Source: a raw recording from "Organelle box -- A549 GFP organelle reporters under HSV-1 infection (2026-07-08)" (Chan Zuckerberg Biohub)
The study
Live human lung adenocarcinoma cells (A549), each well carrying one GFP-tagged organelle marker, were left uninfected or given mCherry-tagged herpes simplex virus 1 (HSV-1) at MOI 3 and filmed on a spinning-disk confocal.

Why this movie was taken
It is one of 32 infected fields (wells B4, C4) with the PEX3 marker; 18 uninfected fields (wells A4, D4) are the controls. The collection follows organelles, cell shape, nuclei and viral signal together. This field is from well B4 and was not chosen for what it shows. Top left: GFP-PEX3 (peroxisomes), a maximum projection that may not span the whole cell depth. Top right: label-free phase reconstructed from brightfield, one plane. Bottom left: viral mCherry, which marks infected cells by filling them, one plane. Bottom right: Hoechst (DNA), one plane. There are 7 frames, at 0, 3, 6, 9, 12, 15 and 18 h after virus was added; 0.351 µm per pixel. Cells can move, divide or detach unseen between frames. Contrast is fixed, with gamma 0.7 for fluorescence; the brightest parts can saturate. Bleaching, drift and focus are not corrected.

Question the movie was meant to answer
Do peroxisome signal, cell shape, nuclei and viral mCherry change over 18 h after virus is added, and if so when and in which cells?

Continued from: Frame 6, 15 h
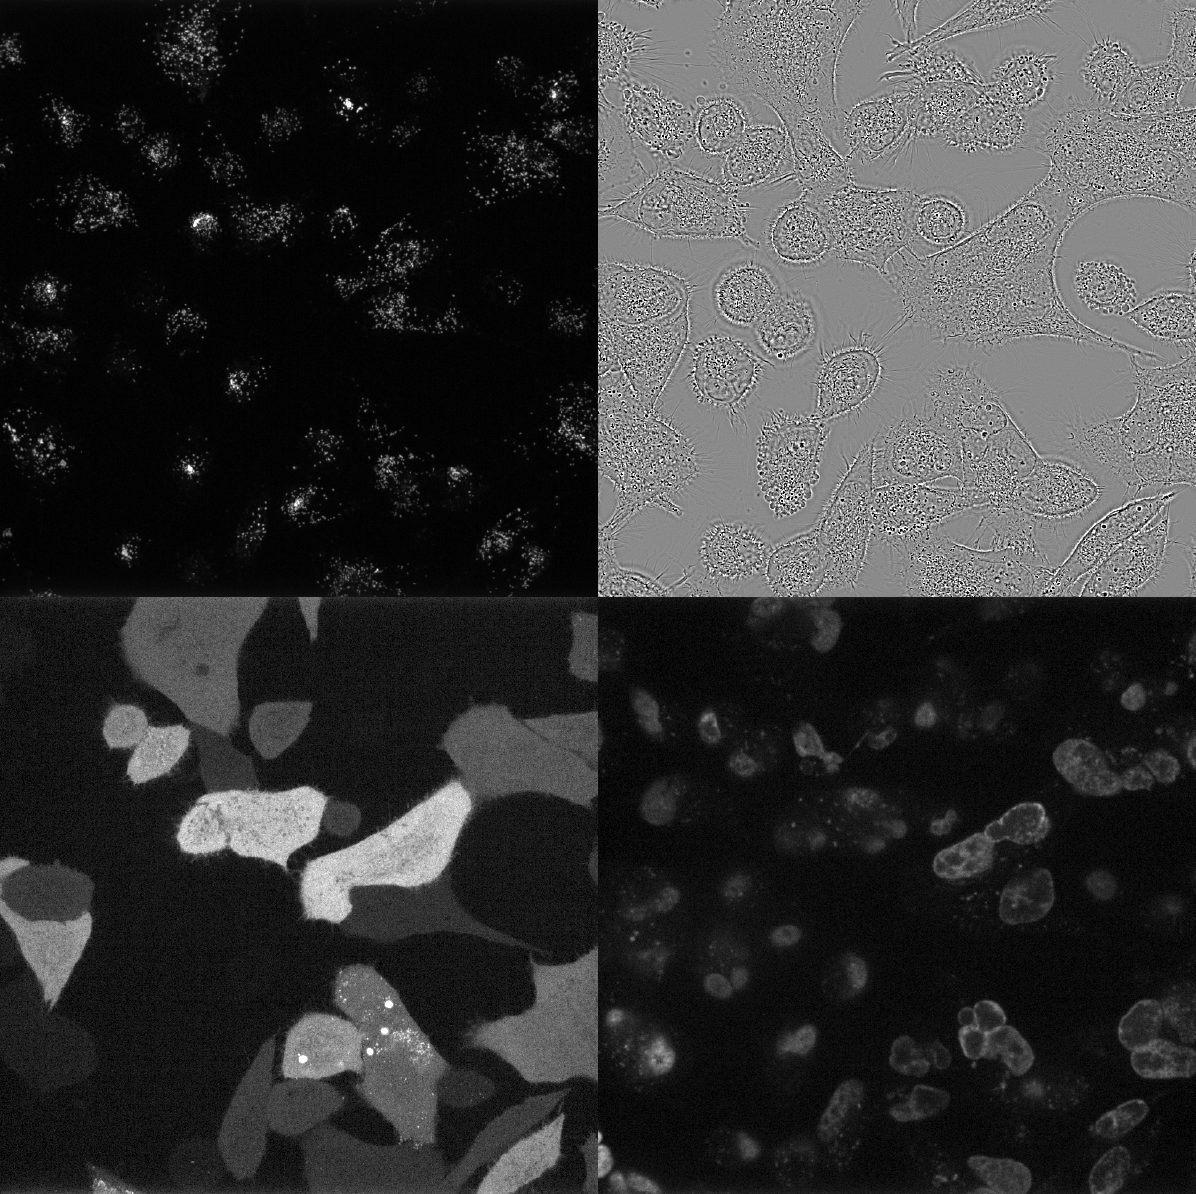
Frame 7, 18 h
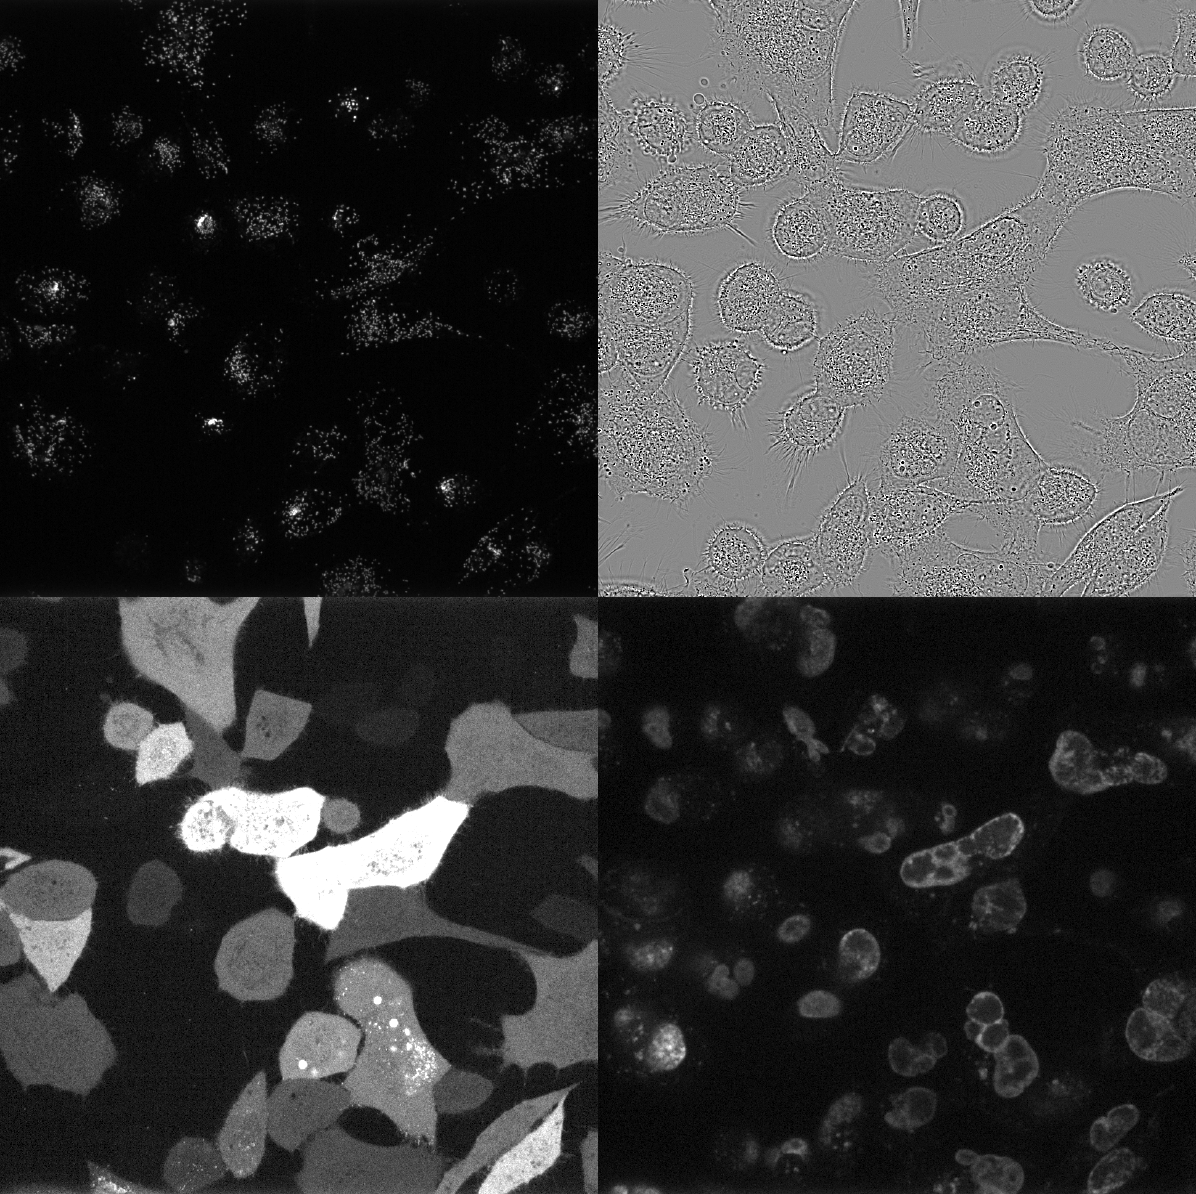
Viral protein production keeps climbing and reaches cells I had counted as negative. The two central cells now saturate, while most positive cells rise less. In the left-central sheet, a retracted cell with at most a trace of mCherry at 15 h has respread and become clearly positive, and its nucleus already has a DNA-rich rim. One member of the rounded pair beside it is faintly positive. This argues against bystander stress for at least these two cells: some were probably infected before reporter was detectable, or infected late by spread. Their blebbing neighbours remain negative.

In the brightest elongated cell, the two nuclei, in contact since 12 h, form one chain, and in the lower one the rounded DNA-poor areas have enlarged until only thin chromatin walls separate them. This is the strongest sign yet of growing replication compartments, though Hoechst cannot identify viral DNA and nuclear lobing contributes.

Peroxisomes spread out as the respreading cell flattened, yet stay tightly clustered in a contracting negative neighbour, supporting control of their arrangement by cell shape. Their abundance does not rise: total PEX3 signal is about 40% of its 3 h level and detected puncta are about half as many, while uninfected fields change little. Host shutoff, detachment and rounding may all contribute.

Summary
HSV-1 expresses its genes inside the host nucleus while the infected A549 cell reorganises around it. At 0–6 h the cells formed a largely closed sheet with visible division and discrete, mostly perinuclear peroxisomes; mCherry stayed at background, though some cells had contracted by 6 h. By 9 h a few cells made detectable reporter and the sheet had begun to retract, leaving fibres at cell edges. Reporter covered about a third of the cell area by 12 h and over half by 15 h, over a wide range of intensity. At 18 h two central cells saturated, while late cells, including one that had just respread, became positive. Such staggered timing probably reflects dose, cell state and possibly some spread. From 9 h in one or two positive cells, and clearest at 15–18 h, nuclei gained DNA-rich rims around DNA-poor areas, consistent with growing viral replication compartments [PMC6832731]. Peroxisomes stayed punctate, clustering in rounded cells and scattering in spread ones, but their total PEX3 signal fell to about 40% of its 3 h level.

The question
The movie answers mostly. Viral mCherry is clear: absent at 0–6 h, in a few cells at 9 h, widespread by 15 h and higher at 18 h, though several blebbing cells remain negative. Cell shape changes from 6 h and clearly from 9 h. Open area grows from about 4% at 6 h to 23% at 18 h, whereas three uninfected fields stay closed or close their gaps, so retraction goes with infection. Rounding and reporter still do not match cell by cell: some cells round before turning positive, and the brightest stay spread. Nuclei change in several positive cells at 9–18 h, but pre-existing lobing and cells leaving the plane limit this. PEX3 signal falls from about 9 h, as in two other infected fields, and hardly changes in the uninfected ones, so bleaching is not the main cause. Some positive cells dim without shrinking; elsewhere rounding and detachment may contribute. Host shutoff is a plausible cause [PMC7925104], and PEX3 dimming need not mean fewer peroxisomes. Hoechst also dims more than in uninfected fields.

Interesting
1. In the brightest elongated cell, two nuclei that probably lay about 50 µm apart at 9 h touch at 12 h within evenly mCherry-filled cytoplasm, and their DNA-poor areas enlarge by 18 h. Two cells may have fused, and replication compartments may be growing while squeezing chromatin aside. I am moderately confident about compartments, less so about cell fusion, and unsure whether the nuclei join. Test with ICP8 labelling, membrane and lamin markers, z-stacks and a viral polymerase inhibitor.

2. A cell flat at 12 h is retracted with at most a trace of mCherry at 15 h, then spread and positive at 18 h. Early rounding may be a reversible phase, perhaps a transient loss of adhesion before late expression. The respreading is fairly certain, assuming it is the same cell; its cause is not. Test with imaging every 10 minutes, an immediate-early reporter, and UV-inactivated virus.

3. One cell carries unusually few, large peroxisomes from 0 h, before any reporter, and probably the same cell still does at 18 h, when faint mCherry appears there. Peroxisome division may be impaired, or GFP-PEX3 expression may be high enough to cause enlargement or clustering. The size difference is clear, the cause a guess. Test with PMP70 and catalase staining, PEX3 dosage, and DRP1 or PEX11β perturbation.

